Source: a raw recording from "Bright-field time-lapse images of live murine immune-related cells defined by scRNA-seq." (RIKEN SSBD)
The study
The depositors filmed single live mouse cells in bright field, then isolated each with an automated cell picker and assigned its type by single-cell RNA sequencing. One set covers three cell lines (T cell, leukemia, hematopoietic progenitor), the other primary blood mononuclear cells.

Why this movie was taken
It is one of many single-cell recordings pairing label-free images with a sequencing-based cell type. This cell was typed as the hematopoietic progenitor line; the three lines were apparently imaged as a mixture (inferred from the file name). Greyscale transmitted light, one focal plane, 20x objective, inverted microscope; there is no fluorescent marker, and brightness is optical contrast that depends on focus. 30 frames, 1 min apart, 0 to 29 min. The field is a 32 x 32 µm crop, enlarged 4x (bicubic) from 100 x 100 pixels to 0.08 µm per pixel, with fixed contrast. The crop appears re-centred on the cell in each frame (inferred), so travel across the dish cannot be read. No treatment or stimulus is recorded; medium, temperature and substrate are unknown.

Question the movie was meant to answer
None is stated for this movie; a neutral one is how, if at all, the cell's outline, size and internal texture vary over 29 min.

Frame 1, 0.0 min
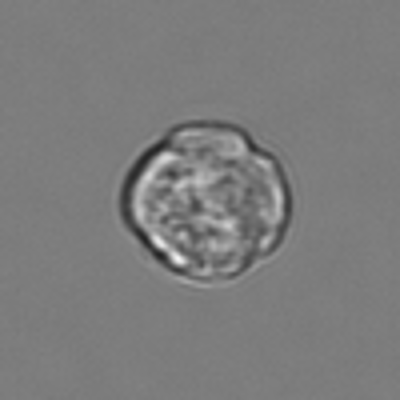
The system is a single blood progenitor cell, from a line that grows as rounded cells with a large nucleus in a modest rim of cytoplasm. Its outline is set by a balance: an actin-myosin cortex under the membrane pulls inward against the pressure of the cytoplasm. Where that cortex weakens or detaches, pressure can push out a bleb. Where actin polymerises against the membrane, the cell extends a broader protrusion instead. In other cells a bleb expands in about 10 to 30 s and is drawn back over 1 to 2 min (PMC4632591). One frame per minute should therefore catch most blebs once or twice, usually while they retract, and miss their expansion. With no stimulus recorded, the movie probes the cell's spontaneous shape changes.

The cell is now intact but not at rest as a simple sphere. It measures about 13 µm across, and one side carries a broad, low cap roughly 6 µm wide, set off by a notch at each shoulder. The cap looks smoother than the granular cell body, suggesting cytoplasm with few organelles, as in a bleb or blunt lobe; one frame cannot say whether it is growing or retracting. A shallower lobe lies nearly opposite. The mottled interior probably combines organelles and nuclear texture, but without a label I cannot trace the nuclear boundary. The continuous, sharp margin gives no sign of lysis.

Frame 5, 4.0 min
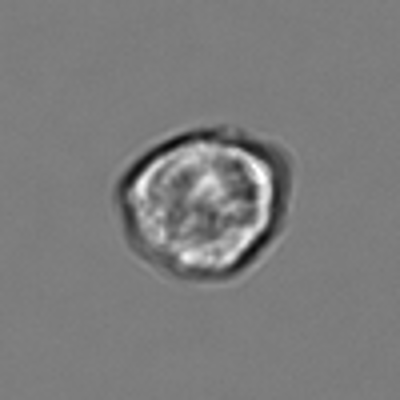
The progenitor is remodelling its surface within a minute or two, forming and losing low lobes while its overall size holds. The notched cap does not last: at 1 min a broader, smooth lobe occupies one shoulder of the cell, and by 2 min that side has flattened and a blunt corner has appeared on another flank. By 4 min the cell is angular, about 14 by 12 µm, with a faint shelf along one side that could be a thin protrusion or a lobe below focus.

A bleb would behave this way: actin reassembles under the detached membrane and myosin draws it back in, while pressure finds another weak spot. That is my preferred guess, but a loosely attached cell rolling over could also move a lobe around its rim or hide it.

The interior pattern changes completely each minute, and the heavier rim at 4 min suggests a focus shift, so I would not read organelle movement from it. The cell's continued shape changes without swelling or collapse suggest that it is alive.

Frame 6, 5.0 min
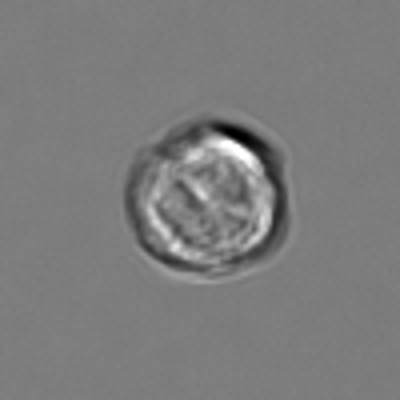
The progenitor has drawn in its corners and rounded up within one minute, while a low lobe now wraps one flank. Its span changes from about 14 by 12 µm to roughly 13 by 13 µm, so the cell has redistributed its contents with no clear change in overall size. Cortical tension would pull corners in this way, while pressure pushes cytoplasm out where the cortex yields.

The new lobe is a smooth crescent up to about 2 µm deep outside the granular body, with a notch at its upper shoulder. A shallower indentation marks the opposite flank. Such broad, low lobes fit blebs better than thin actin-driven sheets, but rolling could also bring an existing lobe into profile.

A straight streak about 3 µm long now crosses the interior. It might be a nuclear fold or a crease in the surface; it is too short and isolated to call a metaphase plate, and one focal plane cannot settle it.

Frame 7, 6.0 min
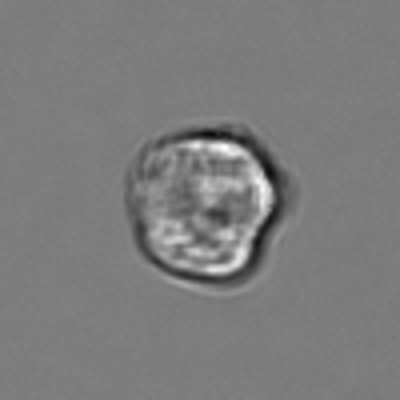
The progenitor has lost the smooth crescent from its flank within a minute, and the opposite side has bent inward. Granular contents now reach almost to the margin where the clear lobe was, so either the cortex pulled the lobe back or organelles flowed into it. The margin there stays close to its former position, which makes refilling at least as plausible as simple retraction.

On the far flank, a shallow concavity, under about 1 µm deep, separates a blunt corner from a rounded lobe that also contains granular material. Uneven cortical contraction could produce this, with the bulges where the cortex yields more. Faint material outside the corner may be a lobe out of focus. The cell still spans about 13 by 13 µm and covers nearly the same area as at 5 min, so it has again moved its contents around without clear volume change.

The straight streak is gone, which favours a transient crease or a feature lost from focus over a stable structure, though rolling could also hide it.

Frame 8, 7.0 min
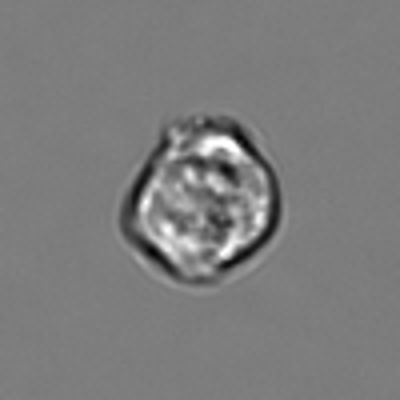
The progenitor has pushed out a ragged cap at one end within a minute, and its body now tapers toward that cap along nearly straight flanks. The cap is about 6 µm wide and 1 to 2 µm deep, with an uneven, finely lumpy edge unlike the smooth lobes seen earlier. Folded, actin-driven ruffles would give this texture. A cluster of small blebs, or a bleb whose membrane crumples as the cortex pulls it back, could look the same, so blebbing alone now seems a less secure explanation.

The flank concavity has gone and a blunt end, roughly 3 µm wide, lies opposite the cap. The cell could be polarising briefly, with a tense cortex along its straight sides and softer ends, but rolling could also bring these features into profile. It spans about 13 by 13.5 µm, much as at 6 min, so the new cap again reflects redistributed cytoplasm rather than growth in overall size.

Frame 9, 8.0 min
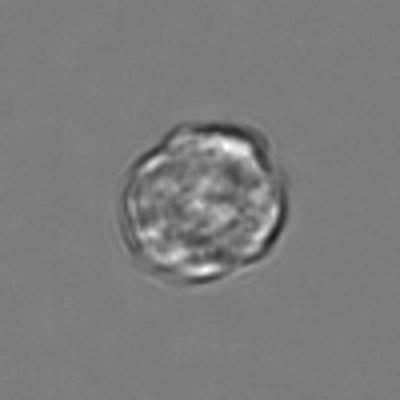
The progenitor has lost its brief taper and rounded up again, and the ragged cap has given way to a smoother, broader lobe at the same end. The lobe is about 8 µm wide and 1 to 1.5 µm deep, notched at both shoulders. If the cell has not rolled, one protrusion has probably spread sideways while its crumpled edge smoothed out. Pressure refilling a folded bleb would do this, but ruffles collapsing as a new bleb formed beside them would look similar, so the mechanism remains open.

The straight flanks now bow outward and the blunt opposite end has become a shallow bulge about 5 µm wide, as expected if cortical tension along the sides relaxed. A doubled margin on one flank may be another thin lobe, or one above or below focus. The polarity suggested at 7 min was at most transient. The cell still spans about 13 µm, so it is changing shape without clear volume change.

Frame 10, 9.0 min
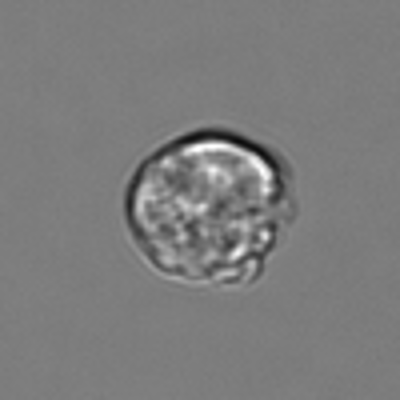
The progenitor now confines its surface activity to one sector, where the membrane is thrown into folds, while the rest of the cell is smoothly rounded. The notched lobe and opposite bulge seen at 8 min are gone, and an even arc spans well over half the rim, as a uniformly tense cortex would produce. Along the remaining flank, several narrow folds or lobes, each about 1 µm wide, crowd together and project up to about 2 µm. Their curved, finger-like profiles favour actin-driven ruffles over a single pressure-filled bleb, though clustered small blebs or a crumpling, retracting bleb remain possible.

This flank was smooth a minute ago, so the folds either formed quickly or rolled into profile. The 8 min note dismissed polarity too firmly: a lasting ruffled region, seen at 7 min and then turned out of view, is also plausible. Faint material beside a weak stretch of margin is probably an out-of-focus flap. The cell still spans about 13 by 12.5 µm, giving no sign of rupture.

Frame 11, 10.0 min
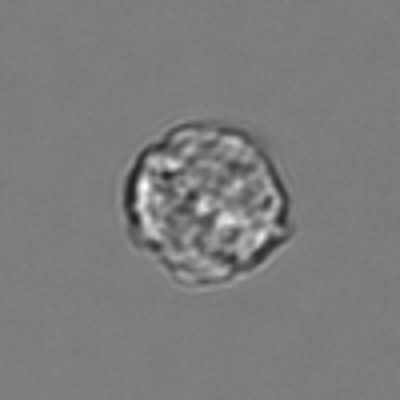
The progenitor has lost its cluster of narrow folds within a minute, and surface activity now appears around much of its rim. The folded flank has become a nearly straight edge about 5 µm long, ending in a pointed corner. This fits folds collapsing back as the cortex pulled the membrane taut, with the corner perhaps a remnant or a small flap seen edge-on.

The formerly smooth arc now carries a low lobe about 6 µm wide and 1 to 1.5 µm deep, with a sharp notch at one shoulder. A second lobe, about 5 µm wide, lies nearly opposite. Both contain mottled material, so they may be older blebs refilled with cytoplasm, or broad bulges between contracted stretches of cortex.

Rolling could hide the folds, but a single persistent ruffled sector does not easily explain lobes on opposite sides, so the lasting polarity raised at 9 min looks less likely. The cell still spans about 13 µm, so its volume shows no clear change.

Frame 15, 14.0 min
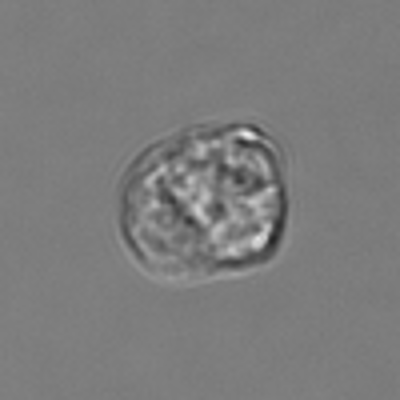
The progenitor keeps reshaping its surface, and one flank gives the clearest hint so far of a bleb filling with cytoplasm. By 11 min the opposing lobes have flattened into a smoother, taut outline, except for a clear crescent about 1 µm deep beside the former pointed corner. At 12 min a granular lobe about 5 µm wide occupies that flank, cut off by a sharp notch; it becomes angular at 13 min and blunt by 14 min. Part of the interior pattern stays in place from 11 to 12 min, so the cell probably turned little in that minute, and rolling is a weaker explanation than usual. Organelles probably flowed into an initially clear bleb before the cortex reshaped it.

This recurrence makes a locally weak or active cortex more plausible than the 10 min note allowed, although a low cap also appears elsewhere at 12 to 13 min. By 14 min a paler, smoother zone borders the opposite flank, perhaps a broad organelle-poor lobe, but its weak margin could reflect tilt or focus. The cell has become slightly elongated, about 14 by 12.5 µm, without evident swelling or rupture.

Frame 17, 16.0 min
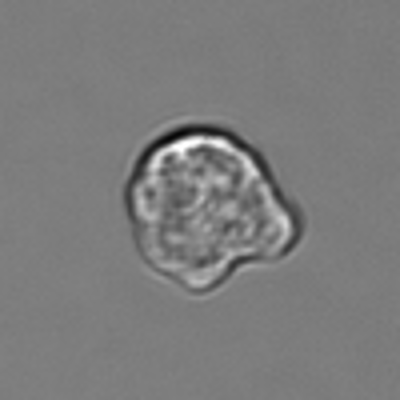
The progenitor stretches and then concentrates its bulging on one side, where two lobes now flank a concavity. At 15 min it is an oval of about 15 by 11.5 µm, its most elongated shape so far, with a small notch in one flank. By 16 min the notch has widened into a bay about 1 µm deep, and the cell spans about 14 by 13 µm. Because the notch deepens in roughly the same place, local cortical contraction is more likely here than rolling alone. It has no partner across the cell, so nothing suggests a cleavage furrow.

Granular cytoplasm fills the blunt lobe on one side of the bay. The lobe on the other side ends in a clear cap about 4 µm wide, as expected if one bulge has taken in organelles and the other is a newer bleb. The far side forms a smooth arc, so the cell may be briefly polarised, although its heavier rim partly reflects focus. The clear cap forms near the pale zone of 14 min, which may have been an early stage of this bulge.

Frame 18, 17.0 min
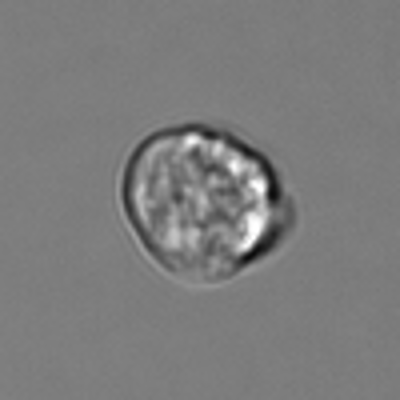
The progenitor has lost its bay and both flanking lobes within a minute, returning to a rounded body about 12.5 to 13 µm across. The margin now runs close to the former floor of the bay, so the lobes seem to have been drawn in more than the bay was pushed out. Cortical actin and myosin rebuilt beneath each bulge could do this, though rolling could turn the lobes out of profile. The rapid loss of the bay strengthens the case against a cleavage furrow.

Where the granular lobe stood, a faint flap about 3 µm wide extends 1 to 1.5 µm beyond the body. It is probably slack membrane left by retraction or part of the lobe now out of focus; a new thin protrusion is also possible. The adjoining flank, smooth at 16 min, is now shallowly scalloped, as uneven contraction or small folds would produce. The weak margin near the former clear cap is probably a tilted or defocused surface, since nothing visibly escapes there.

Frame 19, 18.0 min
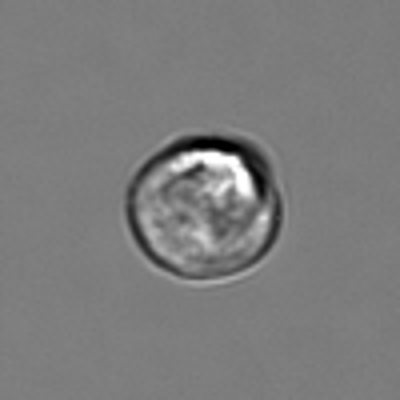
The progenitor has pulled itself into the smoothest, most nearly round outline of recent minutes, as expected if the cortex has regained fairly even tension. The shallow scallops have smoothed out, so they were probably transient folds or local contractions.

The faint flap is gone, and a smooth, continuous arc bounds that flank, still notched at its upper shoulder. Cytoplasm may have filled the slack membrane into a low lobe, or the cortex may have drawn it in; rolling could also bring a different surface into profile. Beside the notch, the margin is much heavier over a long arc, perhaps where the surface is steep or a broad lobe lies above or below focus.

The margin that was weak at 17 min is now sharp, supporting tilt or defocus there rather than damage. The cell spans about 12.3 by 11.7 µm, slightly less than before, but it could simply have become taller as it rounded, so volume loss cannot be inferred.

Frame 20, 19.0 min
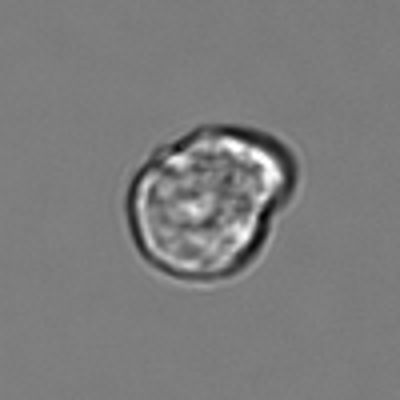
The progenitor has broken its brief roundness by pushing a broad lobe out of one side, so the even tension suggested at 18 min lasted no more than about a minute. The lobe is roughly 8 to 9 µm wide and reaches about 2 µm beyond the earlier margin, where the rim was heaviest. That heavy rim may have been this bulge beginning outside the focal plane. The neighbouring smooth arc has meanwhile drawn in by about 1 µm, leaving a sharp notch, as if cortical contraction there drove cytoplasm into a weaker region; rolling could also exchange these profiles.

Mottled contents fill much of the lobe, so organelles have either flowed in or been carried along. A fold about 1.5 µm wide marks its other shoulder, probably slack membrane or a small bleb. Although the two shoulders now lie roughly opposite, their shallow, uneven indentations do not establish a cleavage furrow. The cell spans about 14.5 by 11.5 µm, consistent with elongation without clear volume change.

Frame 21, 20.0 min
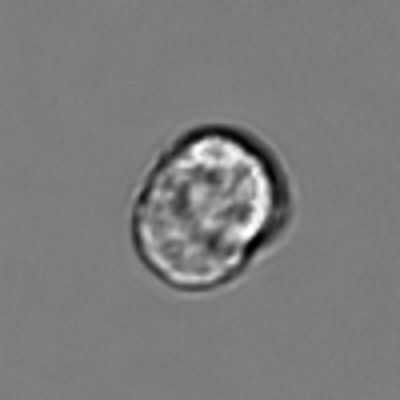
The progenitor has replaced its tall, one-sided lobe with a lower bulge that reaches farther around the flank, yet the body stays elongated, with its long axis turned by about 15 degrees. The lobe's tip has drawn in by roughly 1 µm, while the notch at its lower shoulder now lies about 3 µm farther along the rim. The step at the other shoulder stays in nearly the same place but is flatter, so simple turning in the plane does not explain the shift well. The cortex may be reforming at one edge of the bleb while membrane detaches at the other, as in the travelling "circus" blebs of some other cells; rolling out of the plane could mimic this.

The bulge's outer part is now a thin, granule-poor shelf, probably a shallow lobe or slack membrane partly out of focus. Between the shoulders, a clear cap about 4 µm wide suggests organelle-poor cytoplasm. The cell spans about 14 by 12 µm along its own long and short axes, close to its proportions at 19 min and without clear volume change. The notch's shift further weakens a cleavage-furrow reading.

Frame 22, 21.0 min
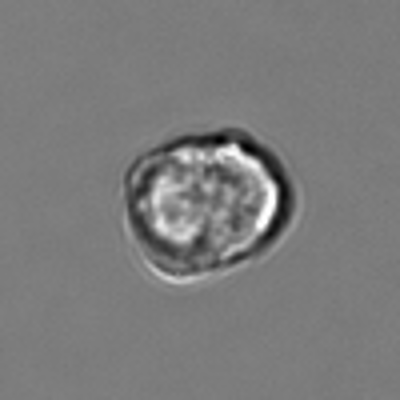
The progenitor has smoothed the shelf-bearing flank and now has a broad peripheral zone on the opposite side. The notch and thin shelf seen at 20 min have merged into a continuous curve at almost the same outer position, so cytoplasm probably filled the shallow lobe, although a shift out of profile could look the same. The clear cap has flattened, leaving a faint bump about 2 µm wide that is probably slack membrane or a small bleb.

On the far flank, a curved boundary inside the cell sets off a crescent 1.5 to 2 µm deep. Pressure may have opened a broad bleb there as the other side was drawn in. Part of the interior pattern is still recognisable from 20 min with little turn, but lies about 1 µm farther from that flank relative to the whole outline. This fits a margin moving outward past the contents better than a large roll. A slight tilt remains possible because the rim contrast changed, and the boundary could be a nuclear edge. No notch can be followed between the two sites, so the travelling bleb suggested at 20 min gains no support. The cell stays mildly elongated, about 14 by 12 µm, without clear volume change.

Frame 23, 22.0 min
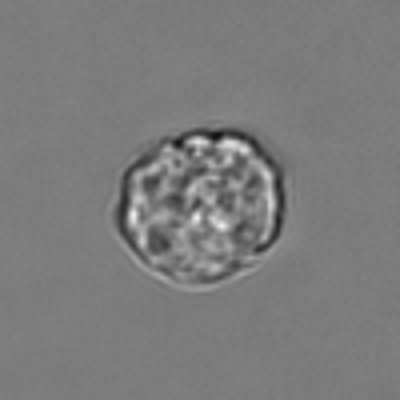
The progenitor has evened out into a rounder body while its surface crumples along one flank. There, two low bulges, each about 3 µm wide and under 1 µm high, meet at narrow notches. One lies close to the faint bump of 21 min, which probably broadened as cytoplasm entered it, and bright, textured material now sits beneath both. Small blebs separated by points where the cortex still holds the membrane would look like this, but so would folds of slack membrane left as the flank relaxed.

The broad peripheral crescent is gone, and granular texture now reaches that margin. Organelles may have refilled a bleb, but the thinner, more even rim indicates a change of focus or tilt, so the bleb proposed at 21 min is less secure. A sharp step on the opposite side, beside a weak margin, may mark the edge of a low lobe outside the focal plane. The cell spans about 13.3 by 12.7 µm, without clear volume change.

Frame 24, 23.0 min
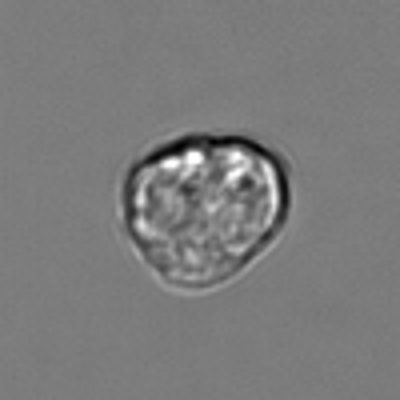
The progenitor has pulled its crumpled flank taut within a minute and now tapers toward the opposite end. The two low bulges have flattened into a smoother edge with one shallow dent between them, as expected if the cortex re-formed beneath small blebs or took up slack membrane. Bright material still lies on either side of the dent, but the heavier rim there suggests a steeper or refocused surface, so I cannot tell whether organelles have moved.

Two nearly straight flanks converge on a blunt end about 6 µm wide. That end has not clearly advanced, so modest flank tightening fits better than a new protrusion, though tilt could also produce the taper. The sharp step of 22 min has become a continuous margin; the low lobe proposed there has either merged with the body or turned out of profile. With no opposing indentation, the dent does not suggest a cleavage furrow. The cell spans about 13.2 by 12.4 µm, without clear volume change.

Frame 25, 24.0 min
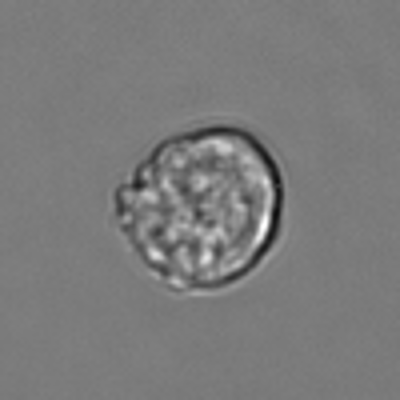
The progenitor has concentrated its surface activity on one flank, where small lobes and folds crowd together, while a smooth arc bounds roughly the opposite half. The flank was smooth at 23 min. It now carries a squarish projection about 3 µm wide and 1 to 1.5 µm high, a narrower bump beside it across a deep notch, and a low lobe next to that. This stepped, lumpy profile fits actin-driven ruffles or a cluster of small blebs pushing between points of cortical attachment; a larger bleb that formed and crumpled between frames is also possible.

The pattern resembles that of 9 min, so polarised activity may recur, although rolling could bring a persistent ruffled region back into profile. The taper has rounded out, showing that the flank tightening proposed at 23 min was brief or partly tilt. A small bump farther along the rim may be another bleb. The cell spans about 13.3 by 13.1 µm including the projections, and its continuous margin gives no sign of fragmentation or clear volume change.

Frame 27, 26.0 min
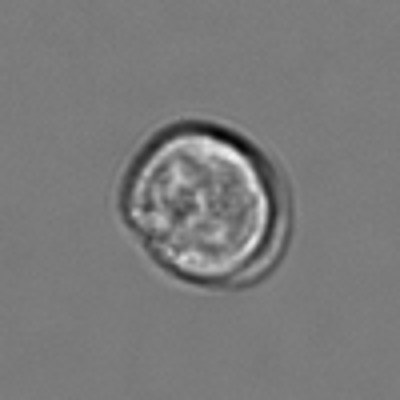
The progenitor shifts its bulging from the crumpled flank to the opposite side, where a broad, clear crescent now gives one of the movie's strongest hints of a bleb. At 25 min the small projections have given way to a rounded lobe about 3 to 4 µm wide beside a deep notch, so they probably merged or filled with cytoplasm. By 26 min that lobe is gone, leaving a nearly straight, slightly dented flank, as if the cortex had drawn it in.

The crescent, absent at 25 min, spans roughly 10 µm and reaches about 1.5 µm beyond a sharp inner arc that continues the body's margin. Membrane lifting off a cortex left behind, with fluid entering before organelles, would look like this. Contraction at the lobe might have driven that fluid across, but a thin sheet or a lobe outside focus is possible, and the heavier rim shows that focus or tilt changed. The body without the crescent spans about 12 µm, giving no clear volume change.

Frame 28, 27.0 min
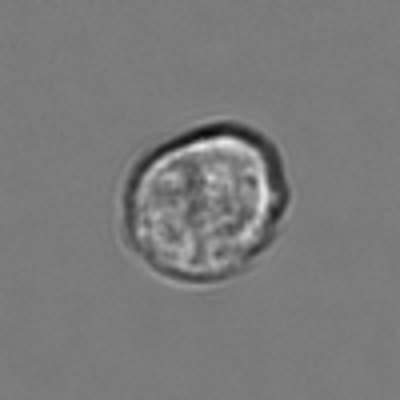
The progenitor has dismantled most of its broad, clear crescent within a minute, leaving a small pointed fold on that flank. The fold projects about 1 to 1.5 µm, with a stepped, flattened margin beside it that has drawn in close to the crescent's former inner arc. Actin and myosin rebuilding beneath a bleb would pull in and crumple its membrane this way, and in other cells this takes a minute or so. Retraction therefore fits better than refilling with organelles, at least along the stepped margin, although a collapsing thin sheet or rolling could look similar.

The opposite flank, dented at 26 min, has rounded out, as expected if retraction pushed cytoplasm back toward it. Between them, a third stretch has flattened into a nearly straight edge about 6 µm long, perhaps under raised cortical tension. The cell spans about 13.2 by 12.9 µm, so it has again changed shape without clear volume change.

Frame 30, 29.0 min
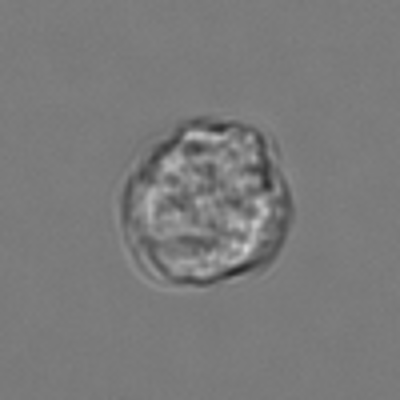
The progenitor ends the movie still remodelling, with smooth lobes on two opposite flanks and a blunt, granular end between them. At 28 min the formerly dented flank carries a broad, pale lobe with a thin margin, while small, ragged bumps line the surface near the pointed fold. By 29 min the pale lobe is lower, with a doubled margin. Across the cell, a crescent about 7 µm long and up to 2 µm deep begins at a sharp step, as expected if membrane lifted off a locally weak cortex. The blunt end, about 6 µm wide, has nearly straight sides, perhaps under tension.

This crescent lies on the flank where one receded at 27 min. A bleb may have reopened there, but the thinner rim suggests altered focus or tilt, so the retraction I favoured then is less secure.

The cell spans about 13.5 by 13.3 µm. Across 29 min it shows no division, evident lysis or lasting polarity; repeated local cortical yielding and recovery remains the likeliest explanation, with ruffling and rolling unresolved.

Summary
A blood progenitor's shape reflects a balance between its contractile actin-myosin cortex and internal pressure. Where the cortex weakens or detaches, cytoplasm can push out a bleb; rebuilt cortex can draw it back. In other cells expansion takes 10 to 30 s and retraction 1 to 2 min (PMC4632591), so this movie mostly catches blebs already formed. Actin growth can instead fold the membrane into ruffles. No marker shows these molecules here, so the mechanism is inferred.

The progenitor remodelled its surface throughout. It began with a notched cap (0 min), which was gone by 1 min, and formed a smooth crescent at 5 min that was lost by 6 min. A ragged cap at 7 min became a smoother lobe at 8 min, and narrow folds crowded one flank at 9 min. The cell stretched most at 15 min, formed a bay between two lobes at 16 min, lost it at 17 min and was nearly round at 18 min. A broad lobe at 19 min left the body elongated through 21 min. Crumpling followed at 22 and 24 min, then a clear crescent at 26 min that mostly disappeared by 27 min. Lobes on opposite flanks at 29 min show that activity had not stopped. Repeated cortical yielding and recovery is the likeliest explanation.

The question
The movie answers the question partly. The cell's outline clearly varies, often within one minute: compare 0, 8, 17, 22 and 29 min, and the rapid sequences at 16 to 19 and 26 to 27 min. Its size shows no clear trend: its long and short axes range from about 11.5 to 15 µm, and its outlined area stays within about 10% of the median. Unknown height prevents a volume measurement. Its internal texture usually changes as much in one minute as between distant frames. Parts of it stay recognisable at 11 to 12 and 20 to 21 min, which argues against a large roll then; elsewhere focus, tilt and rolling remain unresolved. The cell neither divides nor visibly lyses. Three other recordings of this progenitor line reshape by a similar amount per minute, and one shows an unmistakable rounded bleb about 3 µm wide. A T-cell-line recording is comparably restless, so outline change alone is unlikely to identify the progenitor.

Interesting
1. Clear crescents sometimes give way to granular cytoplasm (5 to 6, 11 to 12 min) and once to a small fold (26 to 27 min). Fluid may enter blebs before organelles, or the cortex may retract them first. Confidence is moderate for blebbing, low to moderate for the order of filling, best at 11 to 12 min. Membrane, actin and organelle labels, filmed in 3D every few seconds, would separate these from rolling; myosin inhibition would test contractility.

2. Crumpled, folded flanks recur (7, 9, 22, 24 min) between smoother phases. Ruffling may alternate with blebbing, or folds may be slack membrane left by retraction. Confidence is high that the outline's texture changes, low on its cause. Live actin imaging with Arp2/3 inhibition would test ruffling, but lowering Arp3 makes T cells bleb (PMC7028084), so folds and blebs must be scored separately.

3. A notch shifted about 3 µm along the rim at 19 to 20 min while the other shoulder stayed put. A bleb may have travelled as cortex reformed behind it. Confidence is low, since the notch could not be followed at 21 min. Fast 3D cortex imaging with surface beads would distinguish travel from rolling.

